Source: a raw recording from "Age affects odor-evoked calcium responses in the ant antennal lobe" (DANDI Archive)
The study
The authors image odour-evoked calcium signals in the antennal lobe of living clonal raider ants (Ooceraea biroi), and ask whether odour coding differs between young, nurse-like ants (about two weeks old) and older, forager-like ants (about two months old). Five general odorants, two alarm pheromones or the paraffin oil solvent were given.

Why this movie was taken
It is one recording of many in that comparison, not chosen for what it shows. A 61-day-old worker received 3% 4-methyl-3-heptanone (alarm pheromone), triggered from 2.4 to 7.4 s; arrival at the antenna is not marked. GCaMP6s in Orco-positive olfactory sensory neurons reports calcium in their axons in the glomeruli. Two-photon, right antennal lobe; up is lateral and right anterior, though the picture may be rotated or mirrored. Top row: mean of 4 planes 25-70 µm deep; bottom: 4 planes 85-130 µm deep. Left: fluorescence, contrast set per row. Right: change from the first 3 volumes (dark grey none, brighter a rise, black a fall). 40 volumes, 1.21 s apart, 0-47.18 s; 0.385 µm per pixel. Only 8 of 33 planes are used. Planes were aligned in x and y only: depth shifts can cause flicker or mottling, and bleaching slow dimming.

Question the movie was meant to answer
Does calcium in the antennal lobe change around the odour delivery, and if so where, when and for how long?

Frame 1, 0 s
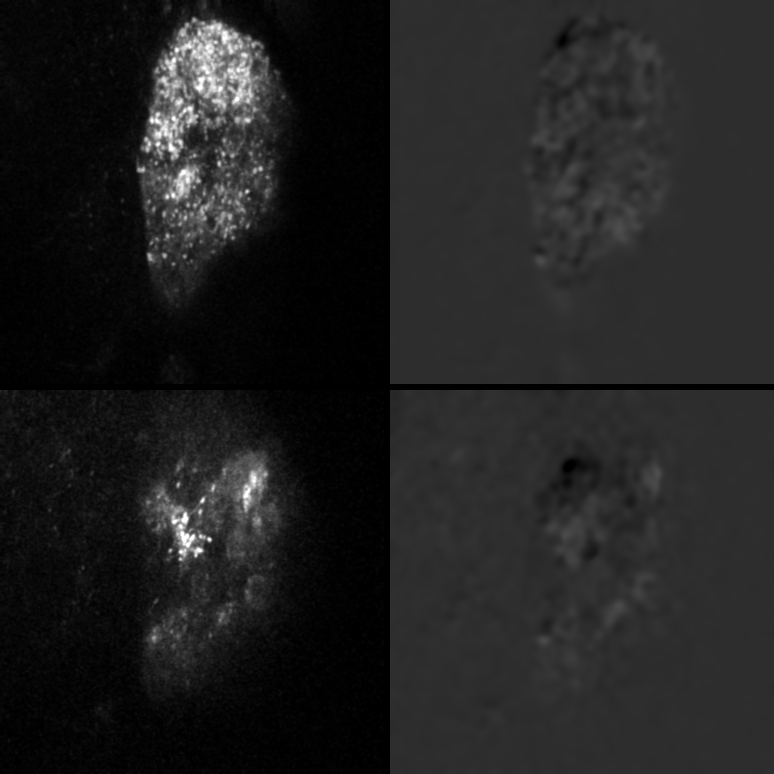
The Orco-positive sensory neurons are at rest, since odour delivery is not triggered until 2.4 s. Their cell bodies lie in the antenna, where Orco pairs with a tuning odorant receptor to form an odour-gated ion channel. In insects generally, axons of neurons sharing a receptor converge on one glomerulus, where spikes open calcium channels and transmitter release excites projection neurons and local interneurons. GCaMP6s therefore reports the sensory input to the lobe, not its output. Earlier work in this ant found that alarm pheromones activate only a few of roughly 500 glomeruli, so 4-methyl-3-heptanone may produce a local signal in this older worker.

In the shallow planes, axon terminals fill the lobe as dense puncta, brighter in some regions, reflecting terminal density, sensor level and resting calcium together. In the deep planes, labelled axons form a punctate cluster, possibly a fibre bundle, with fainter peripheral patches that are probably glomeruli around a dim core.

The change map shows only weak, mixed rises and falls, the strongest being a small deep decrease. This volume is part of its own baseline, so these probably reflect small depth shifts, noise or spontaneous firing, and no odour response can be read yet.

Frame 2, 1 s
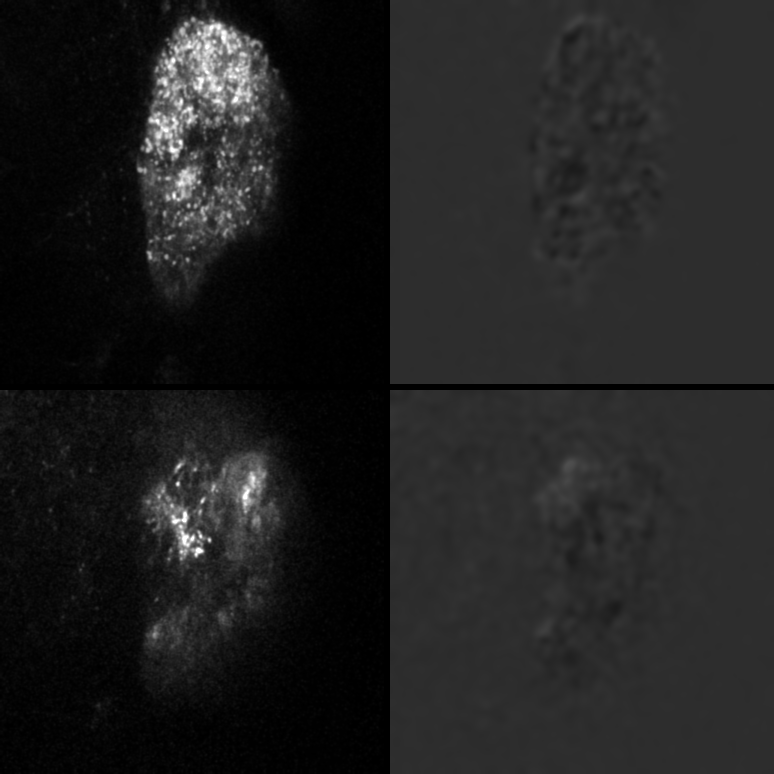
The sensory neurons are still in their unstimulated state, as the odour valve has not yet been triggered, and no glomerulus shows a distinct calcium rise. The small deep patch that was below baseline is now slightly above it, while the weak rise in the neighbouring peripheral patch has gone. Part of that reversal is arithmetic, because both volumes belong to the three-volume baseline.

The deep axons themselves favour movement over firing: a curved row of labelled puncta beside the bright cluster is now clearer, as if a slightly different depth of the fibre bundle had come into view. In a living ant, muscle contraction or haemolymph pumping could probably shift the brain this way, although spontaneous firing in a few axons cannot be excluded. The shallow terminals keep their pattern, with only fine mixed changes. A real response should therefore exceed this flicker and persist in the same glomerulus over several volumes.

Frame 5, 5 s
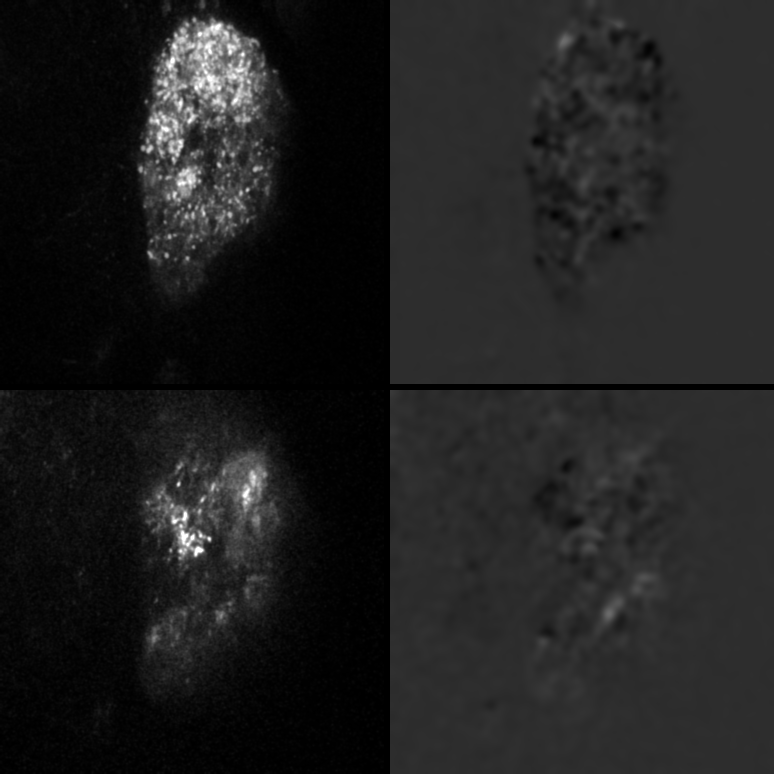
A small group of sensory axons in the deep lobe may be starting to respond to 4-methyl-3-heptanone, but tissue movement remains a strong alternative. After the 2.4 s trigger, a narrow strip at the margin of the dim core, between the two peripheral patches, rises by 4 s. It is stronger and longer at 5 s, with a second spot beside it, where labelled puncta also look clearer. If the pheromone has reached the antenna, receptor–Orco channels would depolarise a few neuron types, and spikes would let calcium into their terminals; the slow rise of GCaMP6s would suit this build-up.

Against this, the same strip and spot already stood above baseline at 0 s, before any odour, and fell slightly below it by 2 s. The bright axon cluster also shows neighbouring losses and an arc-shaped gain, as a depth shift would produce. The shallow terminals show scattered losses, strongest near the lobe's edge, with no distinct glomerular rise. The deep strip is therefore only a candidate response, and its persistence will be the test.

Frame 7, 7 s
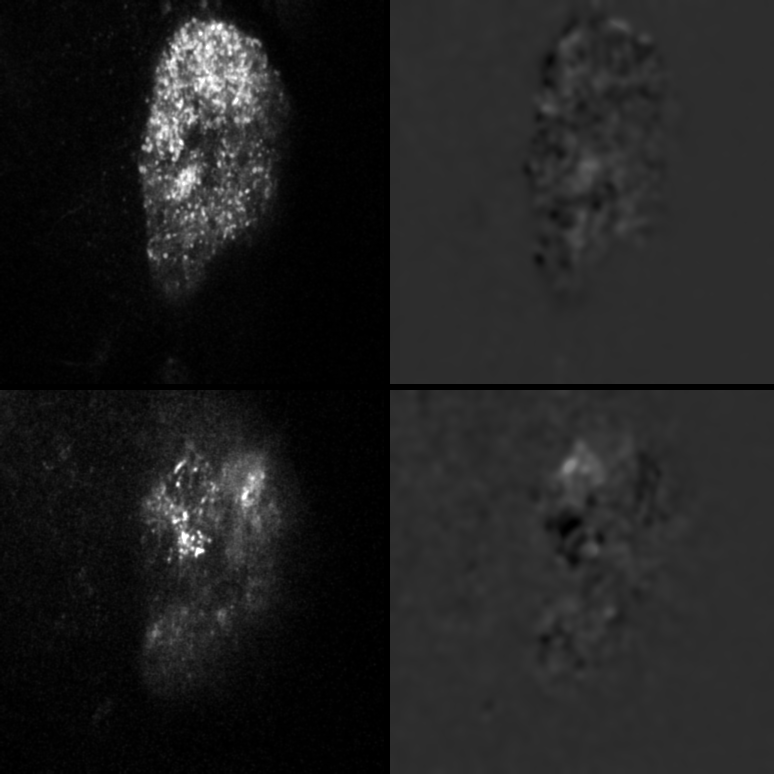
The shallow sensory terminals now show the first change that behaves like an odour response. A compact patch near the centre of the lobe, beside a small bright group of terminals, was flat until 5 s; it rises at 6 s and reaches roughly 25–35% above baseline in its core at 7 s, while its surroundings stay near baseline. It is diffuse and about 7 µm across, as calcium filling the fine terminals of one small glomerulus might look. In another ant of this study, a strong isopropanol response began 5–6 s into the recording after the same trigger time, so the delay is plausible. With only two volumes, a local depth offset cannot be excluded.

The deep candidates look more mechanical. The strip beside the dim core is almost gone by 6 s and only partly back at 7 s, although the pheromone is still being delivered. A new rise lies among axons at the end of the bright cluster farthest from the dim core, faint at 6 s and clear at 7 s. It would suit calcium in a few terminals, but the neighbouring cluster darkens with arc-shaped edges and a few puncta within the rise look sharper, so displacement is at least as likely.

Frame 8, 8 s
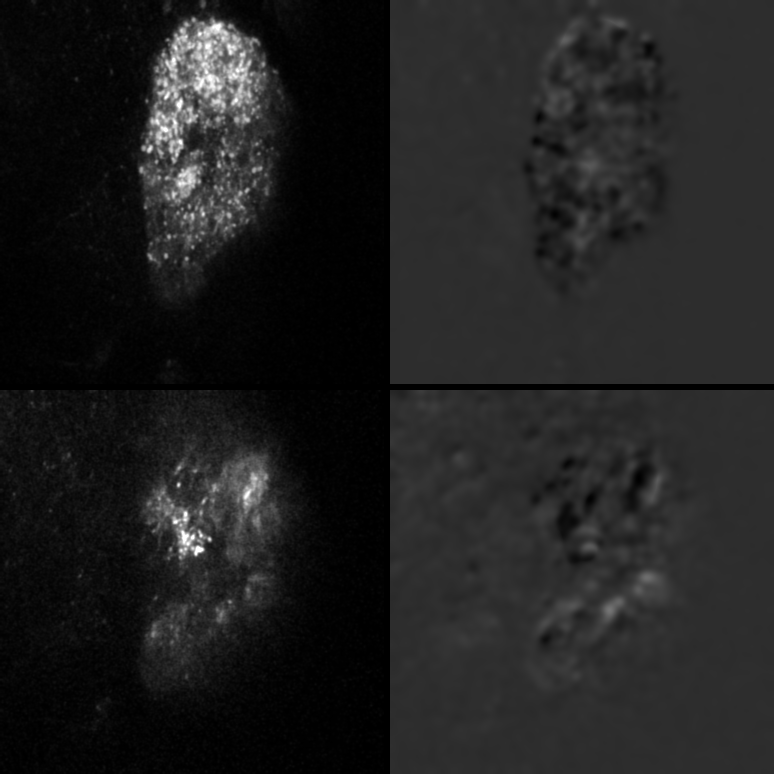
The deep far-end candidate fails: the rise at the far end of the axon cluster disappears within one volume and leaves small falls at several puncta. Because GCaMP6s usually takes longer to release calcium and dim, those axons have more likely moved out of the sampled depth than stopped firing.

At the same time, the strip and spot along the dim core's margin, between the two peripheral patches, brighten again. This return, as the other patch vanishes, suggests the lobe is rocking between positions, probably through muscle or haemolymph movement. One peripheral patch now has a dark edge beside a bright one, as displaced tissue would. Renewed or delayed firing in the strip's glomeruli just after the trigger ends at 7.4 s remains possible.

The shallow central rise, by contrast, keeps its place and most of its height through this swing, at about 30% above baseline in its core. That favours calcium in one group of terminals over simple displacement. A second, fainter and diffuse rise appears near the side of the lobe, between two densely labelled regions of terminals; the first volume was similarly high there, so it is weaker evidence.

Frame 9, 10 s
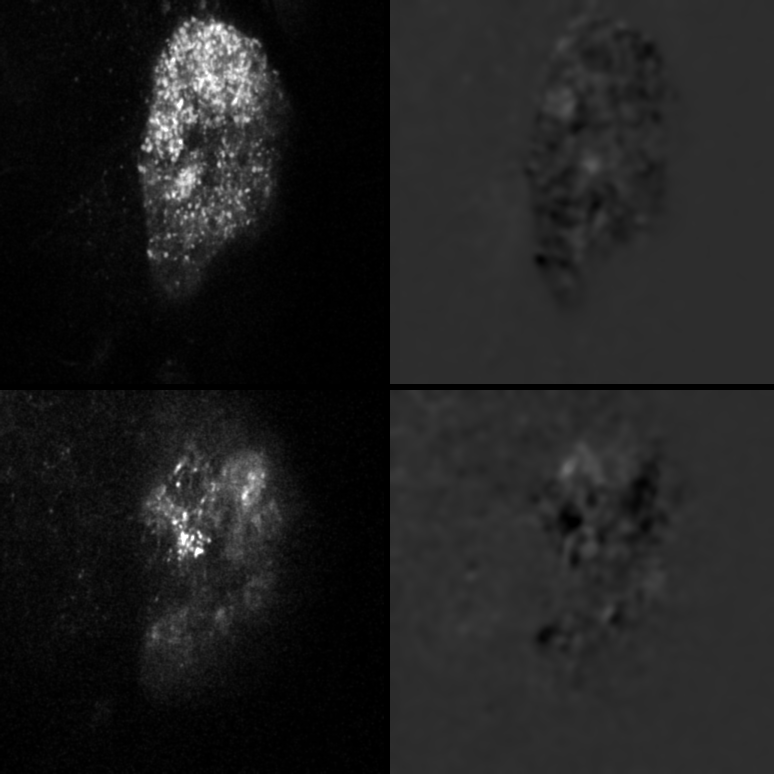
The deep lobe has swung back towards its 7 s state, which strengthens the case that tissue movement, not sensory firing, drives the largest changes here. Within one volume, the strip and spot along the dim core's margin fade to a small bright-dark pair, while the rise at the far end of the axon cluster returns, weaker, with its labelled puncta visible again. Two separate groups of axons trading places twice, faster than GCaMP6s usually dims, is hard to explain by odour-driven calcium. The peripheral patch beside the cluster loses its bright edge but stays below baseline.

The shallow terminals hold the more interesting signal: the central rise has now stayed in place for four volumes through both swings, still about 30% above baseline in its core and about 7 µm wide, a plausible size for one small glomerulus or part of one. A small response that began during delivery and outlasts the 7.4 s trigger end is the simplest reading, although a lasting local depth offset could also produce it. The fainter rise near the lobe's side also remains, while terminals towards the narrow end lose signal, probably by displacement.

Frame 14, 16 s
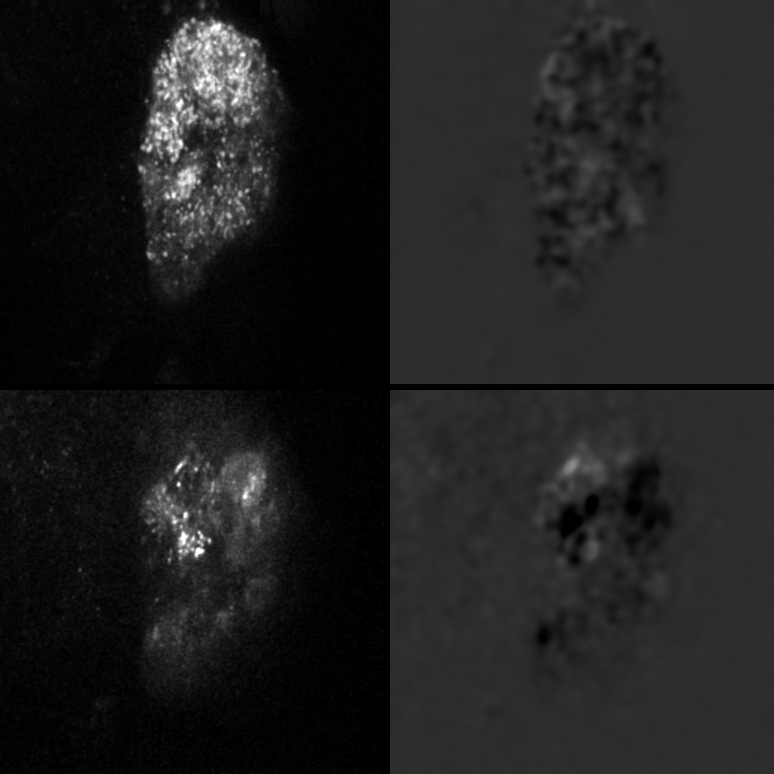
The deep lobe keeps shifting while also settling into a lasting offset, but the shallow central terminals hold their rise well beyond the odour trigger. From 11 to 16 s that rise stays in one place, still about 35% above baseline at 13 s and over 20% at 16 s, easing slowly as mottling grows around it. A slow, compact decline suits a small response to 4-methyl-3-heptanone in one glomerulus, with odour perhaps lingering at the antenna; a local depth offset remains the alternative.

In the deep lobe, no sensory axons show a sustained response. The rise at the far end of the axon cluster weakens by 11 s, peaks at 13 s, gives way to dark puncta about 30% below baseline at 15 s and returns at 16 s. Firing that merely stopped would not take them so far below rest, so rocking tissue is likelier. The strip by the dim core does not clearly take its turn this time, so the lobe probably moves in more than one direction.

The losses are steadier: part of the axon cluster and the neighbouring peripheral patch stay below baseline and deepen. Bleaching alone would not be so patchy, so slow depth drift is likelier, although reduced firing or presynaptic inhibition cannot be excluded.

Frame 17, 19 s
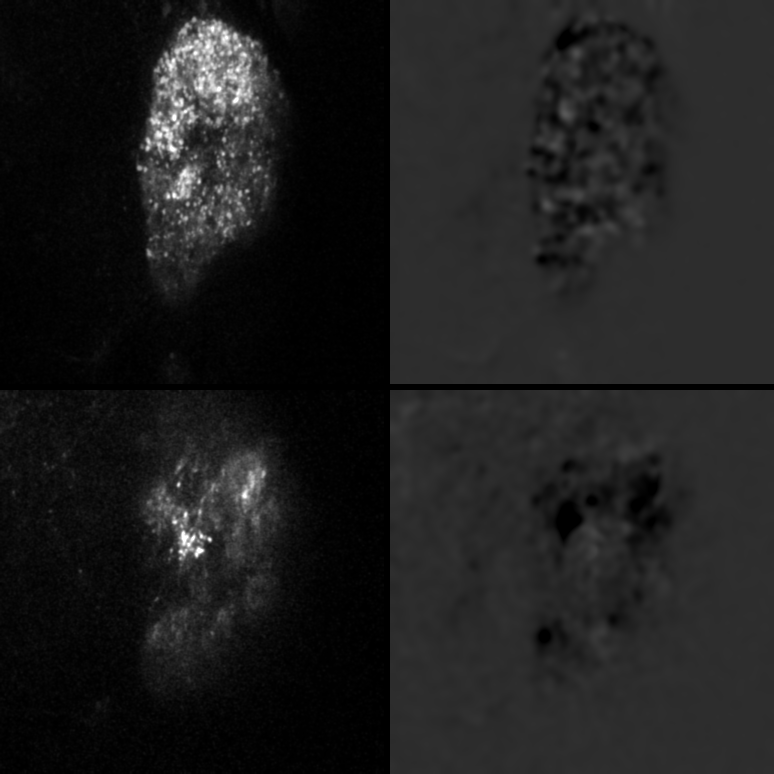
The whole lobe appears to be moving together, with shallow and deep sensory axons changing in the same volumes. At 17 s and again at 19 s, shallow terminals darken near one end of the lobe while a band near the opposite slanting margin brightens, and both changes are weaker at 18 s. In the deep lobe, the rise at the far end of the axon cluster is weaker at 17 s and is still present at 18 s, when the strip by the dim core also brightens; by 19 s both are gone and dark puncta replace the far-end rise. Opposed changes between volumes suit tilt or depth movement better than calcium, which GCaMP6s would report more smoothly. Haemolymph pumping or muscle contraction could drive this, but one volume every 1.21 s cannot reveal its true rhythm.

The central shallow rise dips at 17 s, recovers at 18 s and nearly vanishes at 19 s with the whole-lobe shift, so movement can hide or mimic part of it. The losses in the axon cluster and neighbouring peripheral patch persist, consistent with the lasting offset. A faint, diffuse rise spreads into the dim core at 19 s, too weak and late to assign to the odour.

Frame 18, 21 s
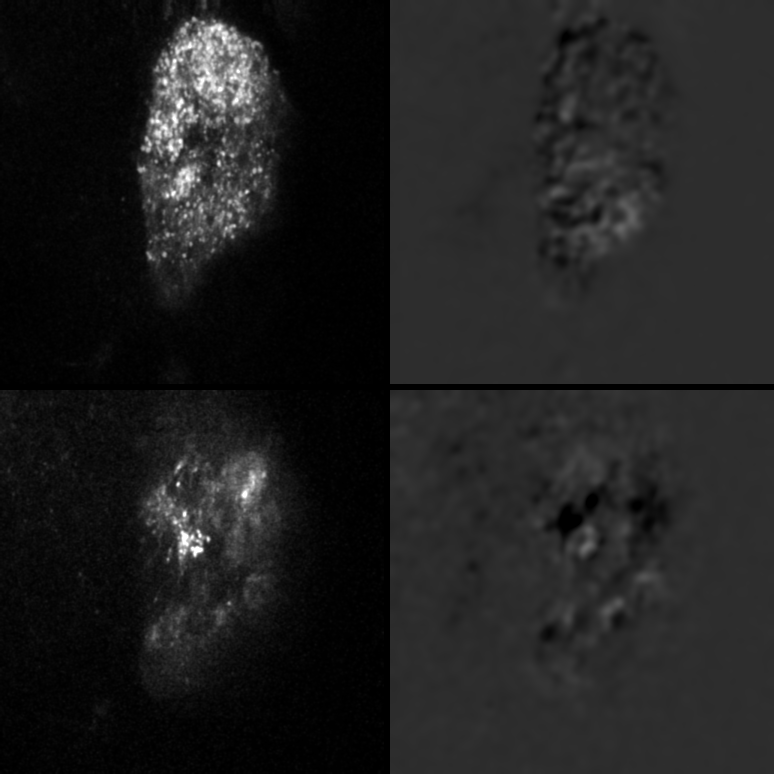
The lobe has shifted again rather than starting a new late response to 4-methyl-3-heptanone. Within one volume, losses ease in the shallow terminals at one end of the lobe and in the deep peripheral patch beside the axon cluster. The band of shallow terminals along the slanting margin strengthens and broadens, with dark curved streaks beside it, in a pattern close to that at 17 s. Since it grows as the opposite end recovers, my simple see-saw picture from 19 s is too narrow; the tissue probably moves along several axes or deforms.

The central shallow rise returns with this shift to about 25% above baseline, so the terminals had been carried out of view rather than gone quiet. It has lasted, with interruptions, since 6 s.

In the deep lobe, the axon cluster keeps its strongest losses but regains a compact, ring-like rise next to them, as displaced bright puncta would produce. The strip by the dim core returns as bright-dark pairs, alongside a faint diffuse rise at the cluster's far end, so these groups do not simply alternate. Spontaneous calcium in the margin terminals remains possible, but they would need to hold their rise through the next movements.

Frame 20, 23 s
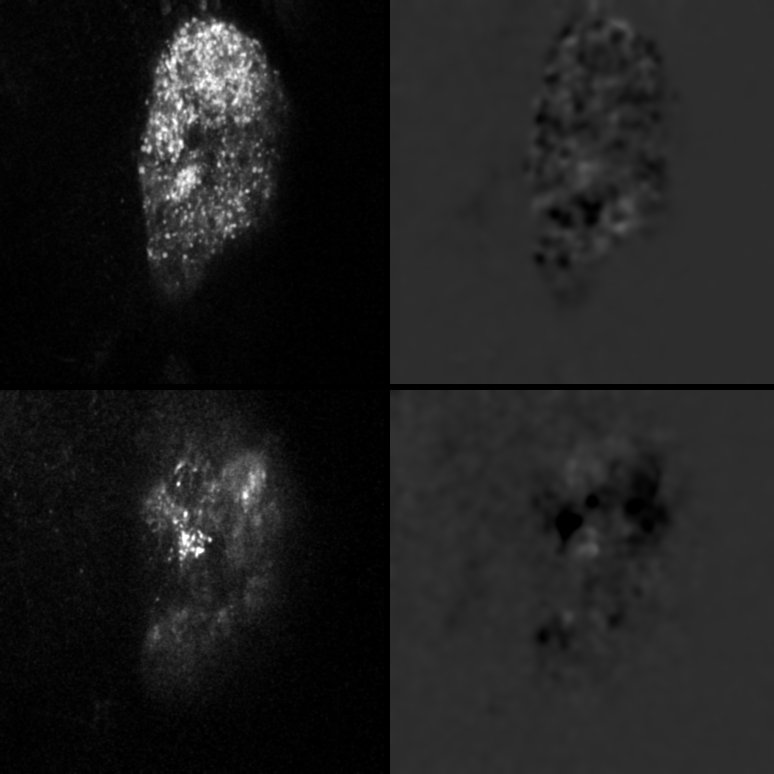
The deep sensory axons are still being carried in and out of the sampled depth, with no sign of a new odour response. At 22 s the far end of the deep axon cluster gives one of its clearest rises, with sharper labelled puncta, while the strip by the dim core is still up. By 23 s the strip is gone and the far-end rise is only a faint haze. Both drop within one volume, faster than GCaMP6s usually dims, so displacement is likelier than a burst of firing that stopped.

The lasting offset also grows: losses in the peripheral patch beside the cluster deepen and spread along it at 23 s, while the cluster's own loss stays in place.

In the shallow lobe, the central rise holds through this swing at about 20–25% above baseline, lower than at 13 s but not gone, so it decays slowly or rests on a depth offset. The margin band shrinks to a smaller remnant and the adjacent terminals darken and stay dark. The band has thus only partly passed the persistence test, and its pairing with a neighbouring loss favours shifted tissue, though weak spontaneous calcium there cannot be excluded.

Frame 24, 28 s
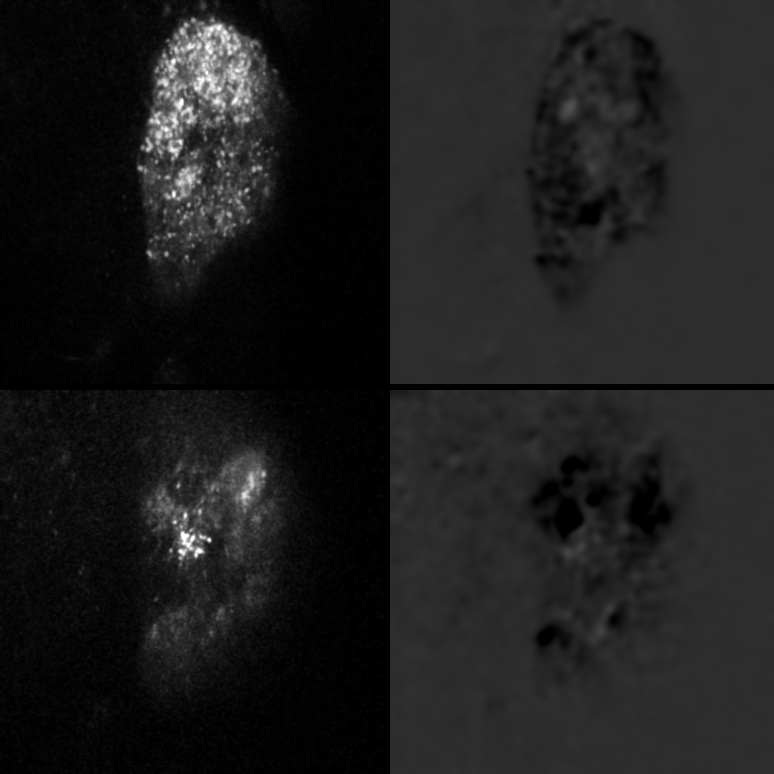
The whole lobe makes another abrupt move at 28 s, about 20 s after the odour trigger ended, and no further sensory axons show a credible calcium response. From 24 to 27 s the shallow margin terminals recover and hold their rise around a small dark spot, so the band was not simply fading at 23 s. The central shallow rise lingers at roughly half to two-thirds of its earlier peak. In the deep lobe, the dim-core strip returns briefly at 24 s, and the axon cluster's far end rises at 25 s and weakens by 27 s.

By 28 s the margin band is largely gone and the far-end rise has become dark puncta, while losses spread along both sides of the shallow lobe. Simultaneous drops at both depths within one volume favour displacement; if the lobe is rounded, a depth shift could take its edge terminals out of the sampled planes. Lobe-wide presynaptic inhibition is possible but would probably dim GCaMP6s more gradually. The lasting losses in the deep cluster and neighbouring patch persist.

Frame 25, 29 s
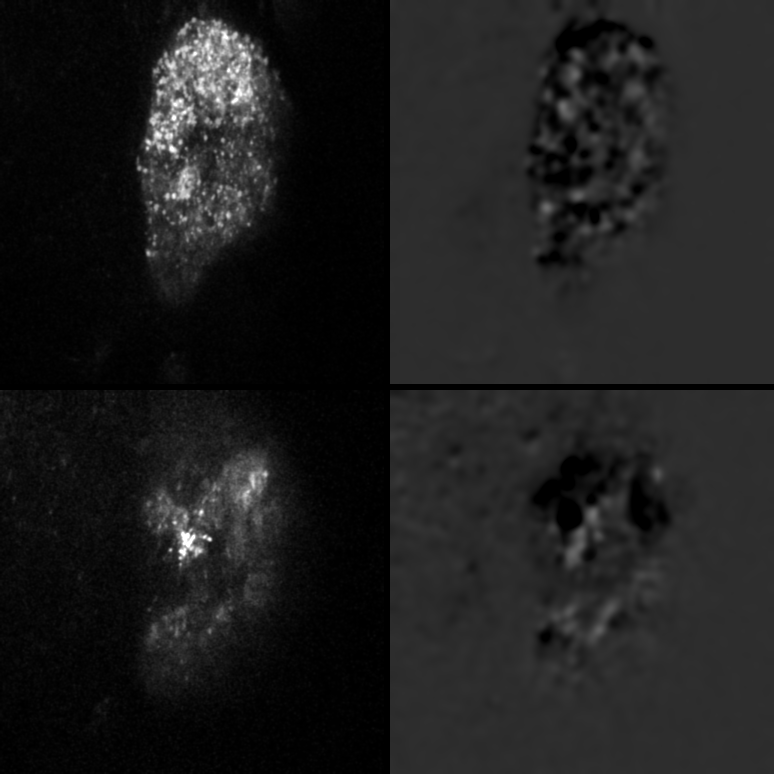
The lobe makes a further jump at 29 s, and the sensory axons look displaced rather than newly active. In the shallow planes, the fairly continuous losses along both sides break within one volume into a coarse mosaic of rises beside falls, each about the size of a few puncta, while terminals at the broad end darken as a cap. Such close pairing suggests a different set of terminals has entered the sampled planes. It also weakens lobe-wide presynaptic inhibition, which would not brighten neighbouring terminals so abruptly.

In the deep lobe, the axon cluster's losses spread and merge through its far end, while an elongated rise appears along the side facing the dim core. Labelled fibres between the cluster and neighbouring patch also look clearer, as if a shift in depth had exposed more of the bundle. The patch across the dim core gains bright-dark streaks. Spontaneous firing in a few axons could be hidden here, but timing and pattern offer no support for a delayed pheromone response.

